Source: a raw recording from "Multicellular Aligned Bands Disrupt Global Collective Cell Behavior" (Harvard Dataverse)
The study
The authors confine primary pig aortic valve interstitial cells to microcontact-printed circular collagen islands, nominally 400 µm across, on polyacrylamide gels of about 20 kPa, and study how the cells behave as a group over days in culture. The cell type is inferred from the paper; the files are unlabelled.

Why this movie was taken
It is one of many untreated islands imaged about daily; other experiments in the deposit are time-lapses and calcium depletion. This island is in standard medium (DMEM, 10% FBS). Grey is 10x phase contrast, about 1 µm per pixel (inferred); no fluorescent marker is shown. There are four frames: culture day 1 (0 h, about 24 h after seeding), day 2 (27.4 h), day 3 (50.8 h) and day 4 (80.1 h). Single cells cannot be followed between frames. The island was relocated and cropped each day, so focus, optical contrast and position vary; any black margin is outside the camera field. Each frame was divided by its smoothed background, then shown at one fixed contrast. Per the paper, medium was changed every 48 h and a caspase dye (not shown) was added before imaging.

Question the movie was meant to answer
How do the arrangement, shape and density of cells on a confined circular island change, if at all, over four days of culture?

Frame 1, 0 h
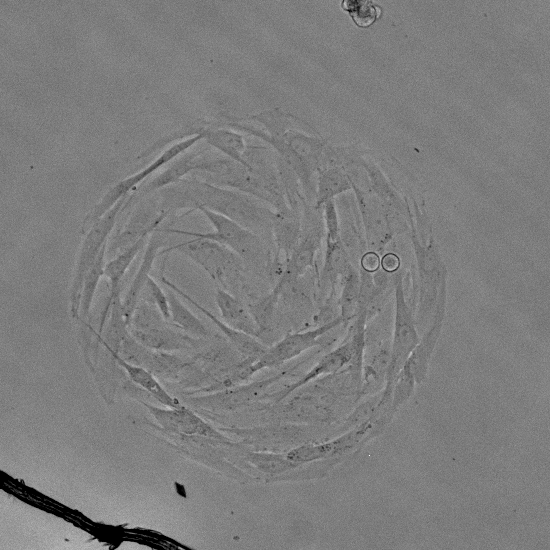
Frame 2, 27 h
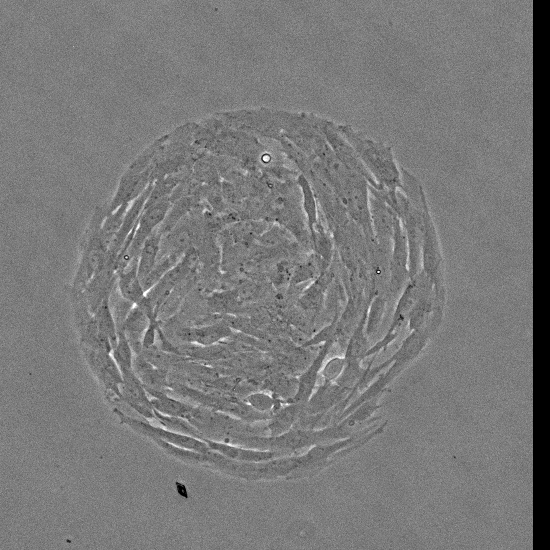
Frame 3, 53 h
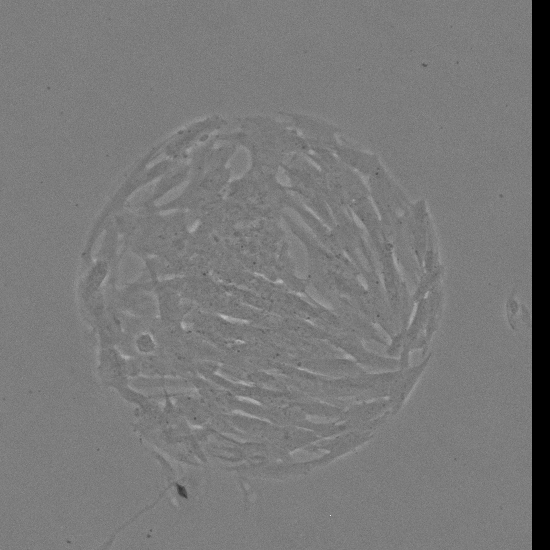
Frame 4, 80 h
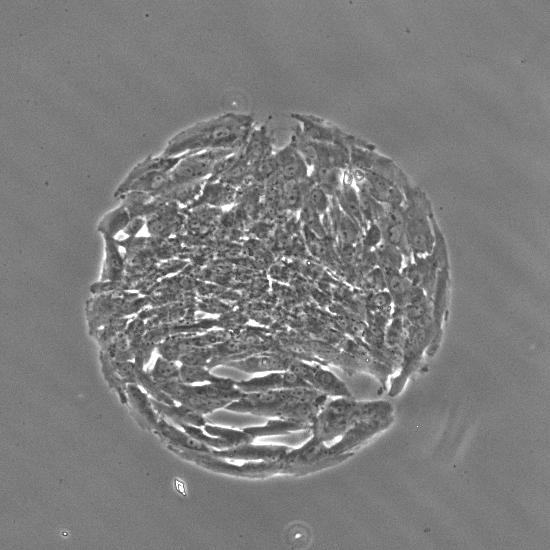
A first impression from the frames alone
Late edge failures lie nearer the two ends of the 53 h axis than those of the 80 h axis. At 53 h, interior cells slope down toward the lower right rim. At 80 h, the axis is nearly straight across, yet the cleft lies below the right-hand horizontal and the left retraction, with its bright openings, is mainly above the left-hand horizontal. The two breaks are therefore roughly opposite each other along a tilted line like the earlier axis. I infer that the breaks may have begun under the older stress pattern and that the axis turned as or after they opened, so the turn could be a consequence of losing anchorage at the tilted poles. The left margin is broad, so its angle is imprecise.

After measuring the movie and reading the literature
Cell island tears near the aligned band's ends
On a small round island of heart-valve cells, one late edge tear opened where the aligned cells had converged a day earlier, but the other two tears do not clearly favour that earlier direction, and a sister island tore at both ends without its cells turning.

Two tests the inference needs, stress at the break sites and the order of break and turn, cannot be run on these files: no forces were recorded with these islands, and both events fall in one 29 h gap.

Valve interstitial cells on a round island are spindle-shaped and can line up into a band across it. By 53 h island 27-2 had such a band, tilted down to the right at 23-29 degrees and fanning into one point of the lower-right rim. By 80 h the island-wide average was near horizontal (+8 to -16 degrees). That change survives degrading the sharper last frame, and the dish did not rotate. But averaging overstates a turn: bottom and lower-left cells flattened, the centre turned slightly, and cells beside the cleft still point at it (20 then 29 degrees).

The reader's geometry holds for one of three breaks. The cleft, at 35-39 degrees, is nearer the older axis (8-15 degrees) than the newer (27-52). The left scallop is a tie (12-15 versus 4-25). A top notch, left out by the reader, is 64-67 degrees off the older axis. The line from cleft to scallop, 23 degrees, does match the older axis. By chance, two of three breaks would fall as close 6.4% of the time, after choosing the comparison by eye; an automatic rim test gave 0.16, with a poor outline.

Each of three other islands has at least one break near an end of its aligned axis. In all four, about 7 of 10 breaks named by eye lie within about 25 degrees of it, an unblinded count. Island 12-2 is clearest: axis 30-35 degrees at 27 and 53 h, an upper-left notch by 53 h (rim test 0.01), an opposite cleft by 80 h, and one off-axis notch. Island 24-1 parted at top and bottom of a near-vertical band (rim test 0.06). Island 21-1 parted at the right, nearer its later axis, and its rim tests fail (0.89, 0.28), with faint rims misread by the outline.

Losing both ends did not turn the band in 12-2; fine texture stayed at 24-33 degrees, and the coarse-scale turn was defocus. So 0 of 3 other islands support a turn from lost anchorage. The lower-right rim of 27-2 was already indented at 27 h, so a weak rim may have contributed.

The best reading is that aligned bands load the rim near their ends, where it tends to give way; that cause is inferred. The nearest work opened models defects opening holes in monolayers. Bands and traction are the source paper's subject by title and record, but it could not be opened; I recall that it reports detachment at band ends. The lagging axis rests on one cleft.

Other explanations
1) Turn independent of the breaks: remodelling, crowding, and bottom cells lying along the rim. For: the turn is strongest at the bottom and lower left while cells beside the cleft keep pointing at it; 12-2 opened both poles with fine texture unturned (30-35 deg at 27 and 53 h, 24-33 at 80 h). Against: no time-lapse. About 55%.
2) Breaks turn the axis (the reader's inference): compatible with order, but one 29 h gap holds both, the cleft neighbourhood did not flatten, and 12-2 did not turn. About 10-15%.
3) The axis turned first, the cleft opened later: not excluded. About 15%.
4) Weak rim or uneven collagen print: the lower-right rim was indented at 27 h. About 20% for the cleft; may act with tension.
5) Coincidence of break positions: 0.025 for two, 0.064 for two of three, post hoc; automatic test 0.16. About 20%.
6) Artefact of focus, contrast or background division: rejected for the axis change in 27-2; cannot make the cleft, which is an open gap with halos. In 12-2 a false turn to about -5 deg at coarse scale does come from defocus. Averaging over the island does exaggerate the turn in 27-2, since local patches disagree. Daily sampling hides the order of events.

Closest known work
Nearest opened: PMC13469578 (opened in part): phase-field model of monolayers; topological defects concentrate stress and trigger holes. Same: failure tied to orientation pattern. Differs: simulation, interior holes, extensile cells, no confined disc edge. Left as new: edge breaks at band ends on a disc, which the source paper may already hold, and the lagging-axis comparison, which is unproven.
PMC8478414 (opened in part): fibroblasts on 344 um printed circles; contractility and adhesion reorient boundary cells between 24 and 48 h. Differs: radial alignment, rigid substrate, no polar tears in the passages read.
PMC10334361 (source; not openable): same system, bands and traction by title and record.
PMC8767198 (abstract only): alignment and defect positions of spindle cells in confined shapes.
PMC10019763 (abstract only): myoblast sheets as contractile active nematics with +1/2 defects.
Duclos et al. 2017, cited inside PMC8478414: not opened.

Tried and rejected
Automatic rim mask and circle fit overshot the rim and caught the crystal. A second automatic outline with a rotation null was clean only for 12-2 at 53 h; elsewhere it took in flare, debris or image margin, or lost a faint rim, so it neither confirms nor refutes the pole rule, and its unfavourable values are reported. Whole-dish rotation: rejected. Contrast, noise and blur as cause of the turn: rejected. 12-2 as a second case of break then turn: rejected; the coarse-filter turn is defocus.

